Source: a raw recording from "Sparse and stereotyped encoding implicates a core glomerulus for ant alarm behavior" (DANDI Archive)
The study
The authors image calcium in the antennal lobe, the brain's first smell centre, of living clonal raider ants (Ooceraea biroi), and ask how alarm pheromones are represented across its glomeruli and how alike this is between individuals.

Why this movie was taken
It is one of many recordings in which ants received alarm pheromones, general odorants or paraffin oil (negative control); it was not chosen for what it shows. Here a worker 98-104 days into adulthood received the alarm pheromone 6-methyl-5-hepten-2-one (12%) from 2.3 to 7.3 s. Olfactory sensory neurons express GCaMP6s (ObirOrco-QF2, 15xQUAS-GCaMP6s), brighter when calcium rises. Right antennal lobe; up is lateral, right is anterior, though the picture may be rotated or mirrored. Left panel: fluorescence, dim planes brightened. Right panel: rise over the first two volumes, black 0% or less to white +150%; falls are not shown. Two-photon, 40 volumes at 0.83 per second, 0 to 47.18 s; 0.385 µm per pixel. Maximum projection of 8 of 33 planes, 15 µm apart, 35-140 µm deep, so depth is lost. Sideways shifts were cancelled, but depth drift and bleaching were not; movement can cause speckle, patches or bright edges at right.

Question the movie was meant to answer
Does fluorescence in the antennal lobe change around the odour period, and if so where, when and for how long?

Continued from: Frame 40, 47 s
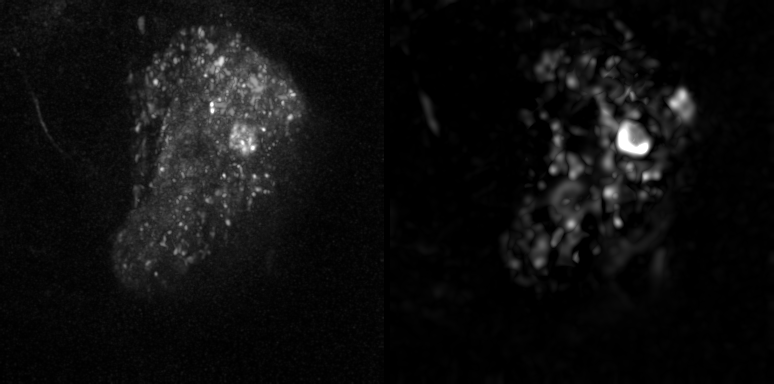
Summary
Ant olfactory sensory neurons carry antennal odour signals into antennal lobe glomeruli, where firing opens calcium channels in their terminals and GCaMP6s brightens. The resting lobe was mottled with bright terminals at 0 s. A fibre outside the lobe moved by 1.2 s, before the odour, and scattered rises appeared from 2.4 s, so the brain was probably already shifting. An elongated interior patch, present at 2.4 s, came and went largely with movement. A rounded, glomerulus-sized knot brightened clearly from about 10 s, 2.4 s after 6-methyl-5-hepten-2-one ended, climbed to about 75% above rest by 31 s and stayed raised to 47 s. Compared with earlier volumes whose other puncta matched best, it was nearly 30% brighter at 11 s and about 45% brighter at 17 s, so its terminals very probably held raised calcium. A second patch at the lobe's edge brightened from 42 to 47 s. Repeated shifts probably caused most other changes.

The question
Yes, probably in one glomerulus, though one trial cannot prove the odour caused it. The knot's rise is first clear at 9.7 s, perhaps with faint gains from 6 s, and lasts to the end, about 37 s. That start fits the window in which responses are measured in very similar recordings, about 10 to 16 s (PMC11265976). In another ant given the same odour, a glomerulus in a similar place brightened from about 7 to 10 s and stayed bright. In a second trial of this ant, however, the knot was already bright before the odour and did not step up. Patches along the cleft and the interior patch begin at 2.4 s and follow movement, and the interior patch also returns at 16, 19, 24 and 29 s. A broader patch beside the cleft, steady from 4.8 to 10 s and halved by 11 s, is a weaker candidate. Decreases are hidden in the map.

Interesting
First, one glomerulus sustained calcium for over 30 s after the odour. I am fairly confident of the calcium rise, moderately confident that odour started it, and unsure what prolongs it: lingering odour, firing that outlasts it or spontaneous activity. Its raised level before the odour in the second trial could be activity carried over between trials or another depth. Repeated odour and paraffin oil trials with long gaps, a calcium-insensitive red marker and depth registration would test this.

Second, the edge patch at 42 to 47 s lies near a spot that flickered with movement from 2.4 s. The same glomerulus may fire late, or similar tilts may expose the same bright terminals. My confidence is low, although at 44 s it was about 15% brighter than in a well-matched earlier volume. Tracking it through the unprojected planes would separate these.

Third, the brain kept moving, but its movement began before the odour, so the pheromone did not start it. Haemolymph pumping, muscle activity or settling at the start of recording are possible causes. Filming the antennae and mouthparts through a longer baseline, in pheromone and paraffin trials, would show whether pheromone adds to it.

